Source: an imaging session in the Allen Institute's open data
# A few deep cells in a higher visual area name the picture on almost every flash

Neurons in mouse visual cortex have a reputation for being unreliable: show the same picture twice and a different set of cells answers. Near the surface of this mouse's cortex, that reputation held. But about 360 micrometres down in the lateromedial area (LM), a quarter of the recorded excitatory cells behaved almost like indicator lamps. Each lit up for one of eight pictures, on nearly every flash, for an hour. Eight such cells were enough to tell which picture was on the screen 98% of the time. Repetition tired them little, shifts of the eye barely disturbed them, and running doubled their signal without changing its meaning. The mouse had nothing to gain by watching.

## The circuit and the experiment

Primary visual cortex (V1) receives the eye's signals through the thalamus. LM borders it, receives much of its output and sends connections back. In both areas, excitatory cells of the upper layers talk mainly to other cortical cells, while those of layer 5 gather input from across the layers and also send results out of the cortex.

The Allen Institute imaged eight fields at once, four of them usable, in a head-fixed adult male mouse whose excitatory neurons made the calcium indicator GCaMP6f. The upper fields lay about 180 micrometres deep, in layer 2/3, and held 253 cells in V1 and 199 in LM. The deep fields lay at 371 and 361 micrometres and held 105 cells in V1 and 136 in LM. Their depth and larger cell bodies suggest the top of layer 5, though no marker confirms this. Signals were sampled about 11 times a second and are given as percentage increases in fluorescence. The glow of the neuropil, the mesh of axons and dendrites around each cell, has been subtracted.

The mouse had been trained to lick when a repeating picture changed. On this day the spout was withdrawn. The eight natural pictures were not its training set, but it had met them in five earlier sessions. Each flash lasted a quarter of a second and was followed by half a second of grey. Over an hour the picture changed 354 times, and 169 flashes were left out. Five minutes of grey screen came before and after, and a short film, shown ten times, closed the session.

The mouse ran on a wheel for 13% of the session, in 97 sprints that typically lasted six seconds and reached 60 cm/s. Picture changes did not trigger them.

## 1. Deep LM holds a set of nearly unfailing cells

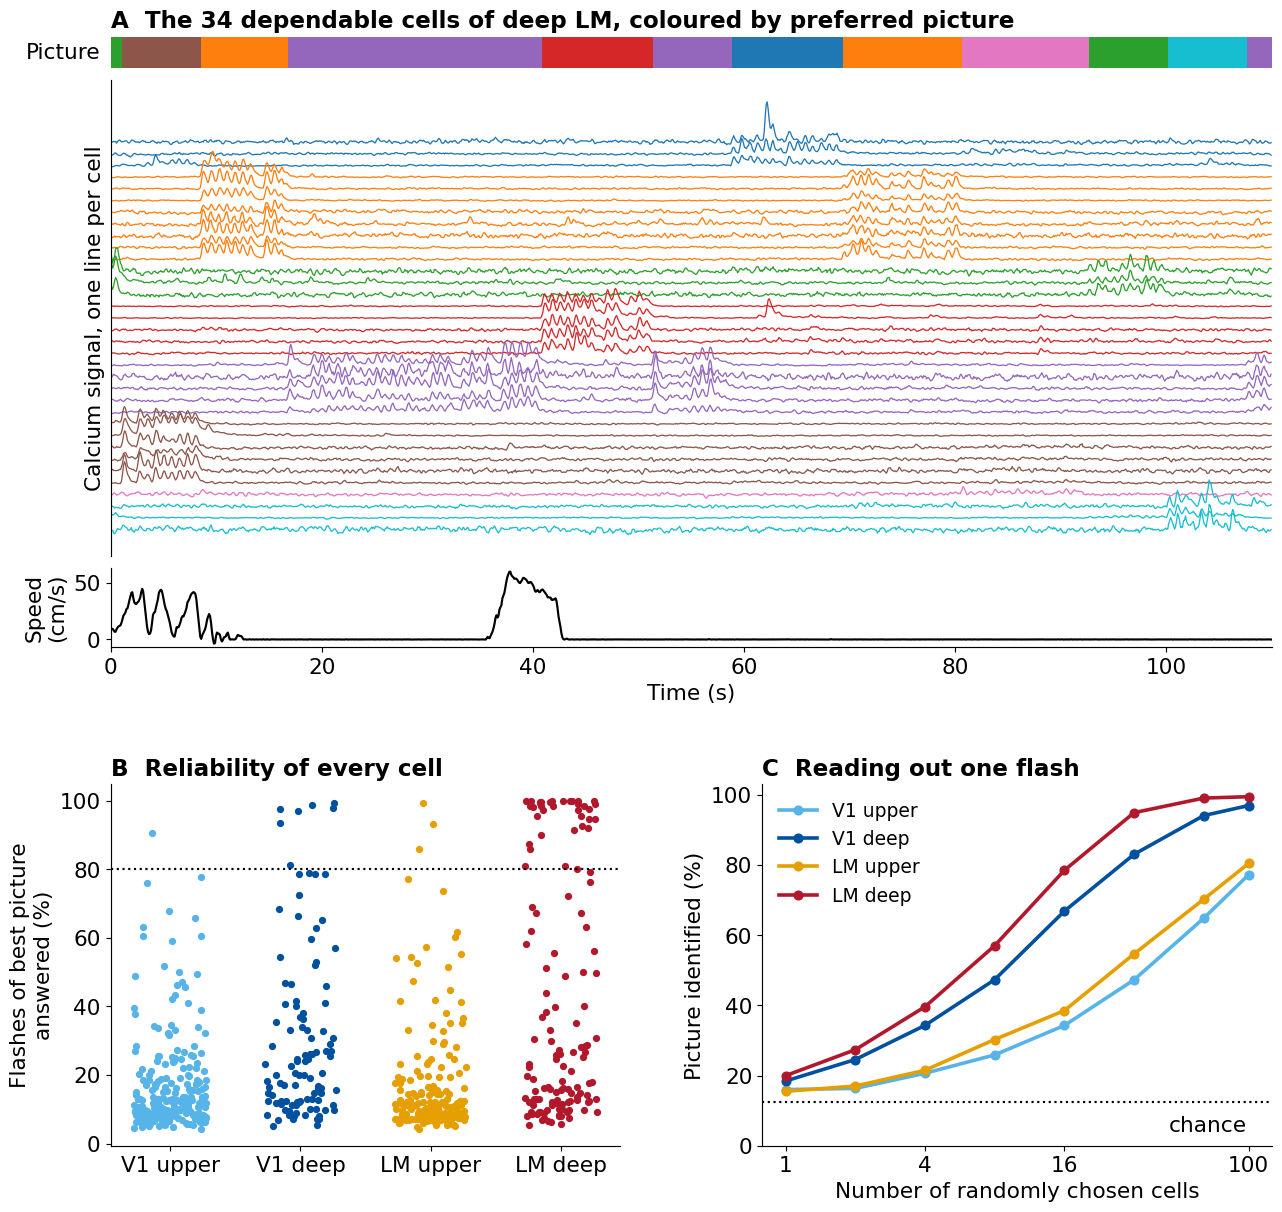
Call a cell selective if picture identity predicts at least 5% of its flash-to-flash variation. By that standard 60% of cells were selective in each deep field, and 19% in each upper field.

Call a cell dependable if, on more than 80% of the flashes of its best picture, its signal exceeded a level that other pictures produced only one time in twenty. Deep LM had 34 dependable cells (panels A and B). Deep V1 had seven, upper LM three and upper V1 one. The typical dependable LM cell answered 98% of its flashes with a signal averaging 38%, and its second-best picture evoked only a twentieth as much. On first flashes, without leftover calcium to help, it answered 93%. Every picture had between one and eight of these cells. They lay scattered, with no clustering by preference.

Quiet cells are harder to find in deep fields. That could inflate percentages, but it cannot explain 34 dependable cells among 136 and only four among the 452 upper cells. The deep LM count stayed near 35 in each half of the hour, with the mouse still, and with the eye steady. Running narrowed the lead: during sprints 47 cells qualified in deep LM, 22 in deep V1 and 22 in the upper fields together. Small signals matter too. With only distinct calcium events allowed, six deep LM cells qualified, against one elsewhere.

These cells are not detectors of one photograph. Nineteen of the 34 also responded reproducibly to the film, and 14 reached a higher peak there than for their picture. They probably respond to visual features that only one of the eight pictures happened to supply, with enough converging input to cross threshold every time.

Other work shows that responsiveness in V1 nearly doubles between superficial layer 2 and layer 4 (O'Herron et al., 2020), and that familiarity makes upper-layer cells more selective (Garrett et al., 2020). Whether five earlier sessions shaped these deep cells cannot be told from one day.

## 2. Eight cells are enough to read the picture

The whole deep LM population identified the picture on 99.7% of single flashes, judged on stretches not used to fit the readout. Chance is 12.5%, and running speed, pupil and eye position together managed 14%.

Thirty-two randomly chosen cells gave 95% in deep LM, 83% in deep V1, 55% in upper LM and 47% in upper V1 (panel C). Eight well-chosen cells, one per picture, gave 98%, 88%, 72% and 68%. The upper fields did hold the information, since each reached 92 to 93% with all its cells, but they spread it thinly.

The deep LM code was also stable. A readout fitted to the first 15 minutes scored 99.6% in the last 15, and one fitted during rest scored 99.8% during running. A few fixed connections could have served a downstream neuron all hour. That a few strong responders carry most of a natural image is known from V1 (Yoshida and Ohki, 2020). Here the same few served on nearly every flash.

Calcium lingering from earlier repeats helps: judged only by each flash's fresh rise, eight cells scored 90% in deep LM and 42 to 66% elsewhere. When only distinct calcium events counted, the whole deep LM population still led with 88%, but the other fields fell to between 64 and 72%, with deep V1 last. The deep LM neuropil also identified the picture on 99% of flashes, so the information extends beyond these cell bodies and may leak into weak cells.

## 3. The selective deep cells adapt less than the tissue around them

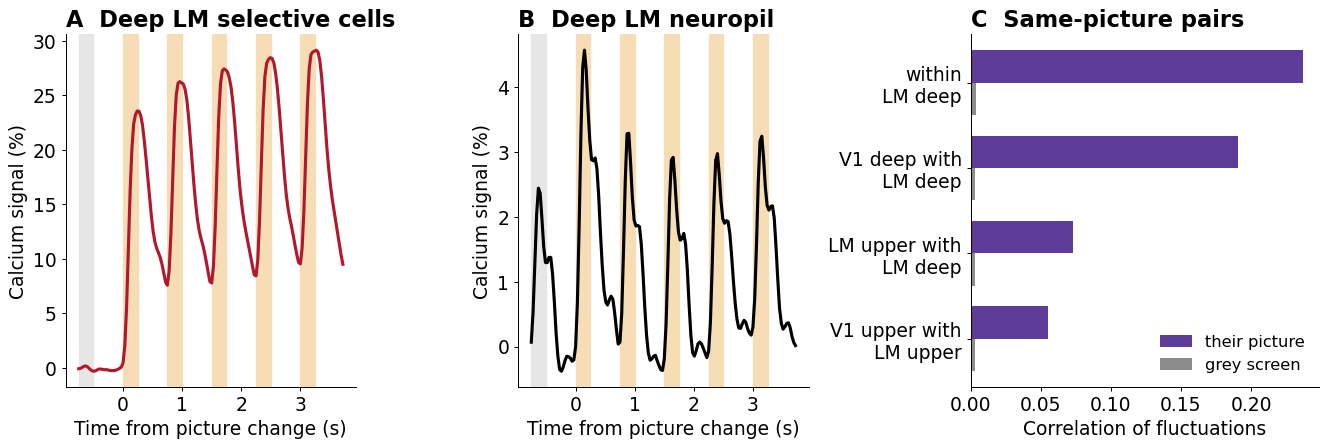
Repeated stimuli usually evoke shrinking responses, and such adaptation has been proposed as the memory that lets mice notice a change in this task (Hu et al., 2021). The neuropil followed that rule. With the mouse still, its rise on the fifth to tenth flashes of a picture was 57% of its rise on the first in deep LM (panel B, flashes shaded), and 34 to 54% in the other fields. Most of the drop came by the second flash.

The selective deep cells that responded at picture onset kept 86% of their first rise, in both areas. Their peaks even grew across repeats (panel A), because of signal left over from the previous flash. With that removed, deep LM cells gave 93% of their first response. Cells chosen by their first-flash response alone kept about 80%.

This was not purely a matter of depth. Onset cells in upper LM kept 83% of their rise, while those in upper V1 kept only 51%. Counting only distinct calcium events, deep LM kept about 80% and deep V1 about 65%. The indicator may also exaggerate responses that ride on leftover calcium.

A plausible reading is that a new picture briefly recruits many weakly driven inputs, which then depress or are inhibited, while the best-matched cells keep going. In this idle mouse, the deep LM cells said much about which picture was present and little about whether it had just changed.

## 4. Deep cells fluctuate together across areas, with no sign of lasting teams

Even a dependable cell's response varies from flash to flash. With the mouse still, and with pupil size, eye position and slow drift accounted for, deep LM cells that preferred the same picture shared these fluctuations. Their average correlation was 0.24, against 0.04 for cells with different preferences. Among dependable cells it was 0.52.

The coupling crossed the border between areas almost undiminished (panel C). Same-picture pairs with one cell in deep V1 and one in deep LM correlated at 0.19. Pairs spanning the two depths of one area reached only 0.07, and pairs spanning the two upper fields about 0.06. The shared fluctuation was brief: a strong flash in deep V1 predicted almost nothing about the next in deep LM.

This looks like a set of assemblies, groups of cells that excite one another and can ignite on their own. The rest of the session argued against that. On the grey screen, the correlation between same-picture deep LM cells fell to nearly zero. Most of a dependable group became active together there 40 times, within the chance range of randomly mixed groups (typically 34). During the film, former partners responded at unrelated moments. The fluctuations were not private to a group either, since they correlated at about 0.5 with the pooled signal of the field's other selective cells.

The simpler explanation is a fast, widespread change in gain that shows most in whichever cells the picture is driving. Consistent with this, removing the fluctuation shared with the neuropil roughly halved the pairwise correlations. Small brain movements may contribute, as group responses correlated with them at about 0.26. Brief or sparse replay could have been missed on the grey screen, where these cells were seldom active.

## 5. Running turns up the deep code

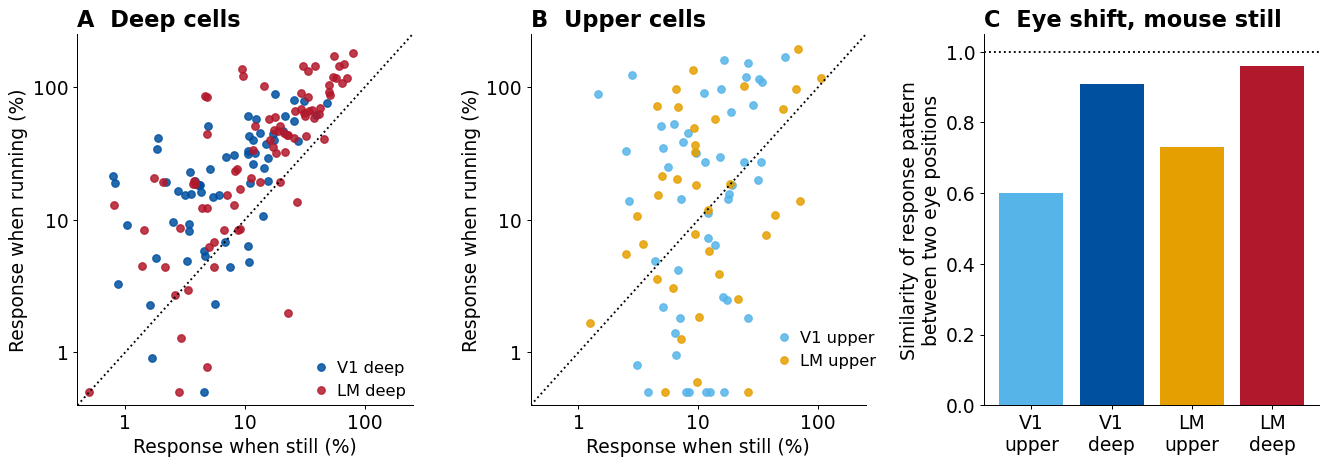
During a sprint, the median selective cell's response to its picture grew 2.1-fold in deep LM and 2.8-fold in deep V1 (panel A). About 86% of selective deep cells increased, including 33 of the 34 dependable LM cells. These are ratios of fluorescence, and the ratios of firing rates may be smaller.

Running mainly amplified what was already there. In deep LM, the mean response to the preferred picture rose from 22% to 52%. The signal during other pictures rose by about three percentage points, and on the grey screen by less than one. Movement of the brain would not be so particular about the picture.

The boost was the same at 10 to 25 cm/s as above 45 cm/s. It began a second or two before the wheel gathered speed and had largely gone three to four seconds after the mouse stopped, while the pupil was still wide. Arousal alone did less: well away from any run, and allowing for slow drift, deep LM responses were about a third larger with the widest pupils than with the narrowest. At roughly matched pupil size, running still doubled them.

Running is known to strengthen V1 responses and to make visual areas easier to read out (Christensen and Pillow, 2022). The early start suggests a signal that accompanies preparing to move, perhaps a neuromodulator. Release from local inhibition is a popular mechanism, but it is disputed (Pakan et al., 2016), and no inhibitory cells were recorded here.

## 6. Running reshuffles the upper cells, probably because the eye moves

Running also doubled the summed response of the 86 selective upper cells, but very unevenly (panel B): 37 more than doubled their response and 27 lost more than half of it. Only nine of the 145 selective deep cells lost as much. Each upper cell's reaction was consistent, correlating at about 0.9 between separate sets of trials.

It would be tempting to call these running-excited and running-suppressed cell types. But when this mouse ran, its eye also moved sideways, by about a fifth of the pupil's width. The eye sometimes took up a similar position at least ten seconds from any run, and the upper responses were rearranged then too. On a scale where 1 means an unchanged pattern after allowing for noise, similarity between the two eye positions was 0.60 in upper V1 and 0.73 in upper LM. It was 0.91 in deep V1 and 0.96 in deep LM (panel C). Matching for time in the session or pupil size changed little.

Among strongly responding cells, the eye shift changed the response at least twofold in 25 of 44 upper cells but only 10 of 72 deep cells. An upper cell's reaction to the eye shift also predicted its reaction to running, with a correlation of 0.59. With eye position matched, similarity between running and rest was about 0.9 in all four fields.

Much of the reshuffling is therefore probably the picture sliding across the retina. Upper cells may need a feature in a precise place, while deep cells pool over a wider region, though receptive fields were not mapped. Eye position is not the whole story, because holding it steady did not make many upper cells dependable.

## 7. Many selective upper cells respond when the picture disappears

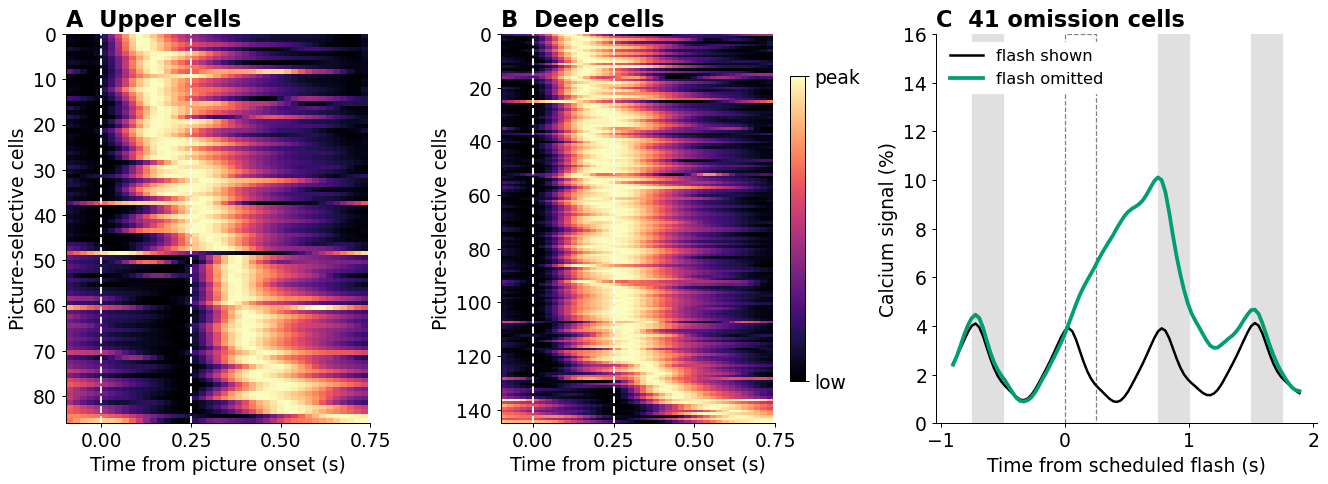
In the upper fields, 38 of the 86 selective cells (44%) responded more when their picture vanished than when it appeared. In the deep fields only 16 of 145 (11%) did so. The contrast reflects abundant deep onset cells, since offset cells were 7 to 8% of all recorded cells at either depth. Panels A and B show each cell's average response, with the picture present between the dashed lines.

Upper onset cells peaked about 0.18 seconds after the picture appeared. Upper offset cells stayed quiet during the picture and peaked about 0.4 seconds after its onset, well into the grey. With only one flash length, a long fixed delay cannot be excluded. Deep cells mostly formed one broad wave that peaked near the end of the flash. The split was the same without neuropil subtraction.

The offset cells were selective for particular pictures, and all eight pictures had some. They responded after the first flash following a change and, as a group, gave no response when a flash was omitted. So they report something that just happened and need no learned rhythm. A cell that prefers darkening at one spot would behave this way when a bright patch returns to grey, as would a cell rebounding from inhibition. The first explanation fits the upper cells' sensitivity to eye position.

## 8. A few cells follow the gaps, or the running itself

Forty-one cells, 6% of the total and spread over all four fields, became more active when a flash was omitted. None was a dependable deep LM cell, and sham omissions placed on ordinary flashes yielded no such cells.

They could be mistaken for surprise detectors, but their timing suggests otherwise (panel C). Their signal began climbing about 0.3 seconds before every scheduled flash, and each picture cut it short. When no picture came, the climb simply continued, from 4% to 10%, until the next flash ended it. Thirty-one of the 41 were more active on the long grey screens than during the hour of pictures, compared with 38% of other cells.

They are probably cells that pictures inhibit and grey releases. Their omission peak did exceed their steady level on grey, 5 to 6%, which leaves room for rebound or expectation. Similar ramps are known in VIP inhibitory neurons during this task (Garrett et al., 2020). Here they appeared in cells labelled as excitatory, with no reward at stake.

About a dozen cells, nearly all deep, tracked running with correlations above 0.4. The two strongest, one in each deep field, reached about 0.6, were not selective for any picture, and followed running on the grey screen too. Sixteen random deep LM cells could rank a running flash above a resting one 96% of the time. The same small population thus carries both the picture and the animal's state.

## What this adds up to

In this mouse, the upper fields gave a sparse account of the screen that depended on eye position and marked both the arrival and the departure of a picture. The deep fields, above all in LM, gave a compact and steady account of which picture it was. Running amplified both.

It is a guess that the deep cells build their steadiness by pooling many fickle upper cells. The weak coupling between depths gives that idea no direct support, and input from layer 4 or the thalamus could serve as well. With one field per area and depth, the fields may have viewed different parts of the pictures, and the two deep ones may straddle the border of layers 4 and 5. The contrast between depths appeared in both areas, which makes it the firmer result. The special standing of deep LM rests on one patch of cortex on one day.

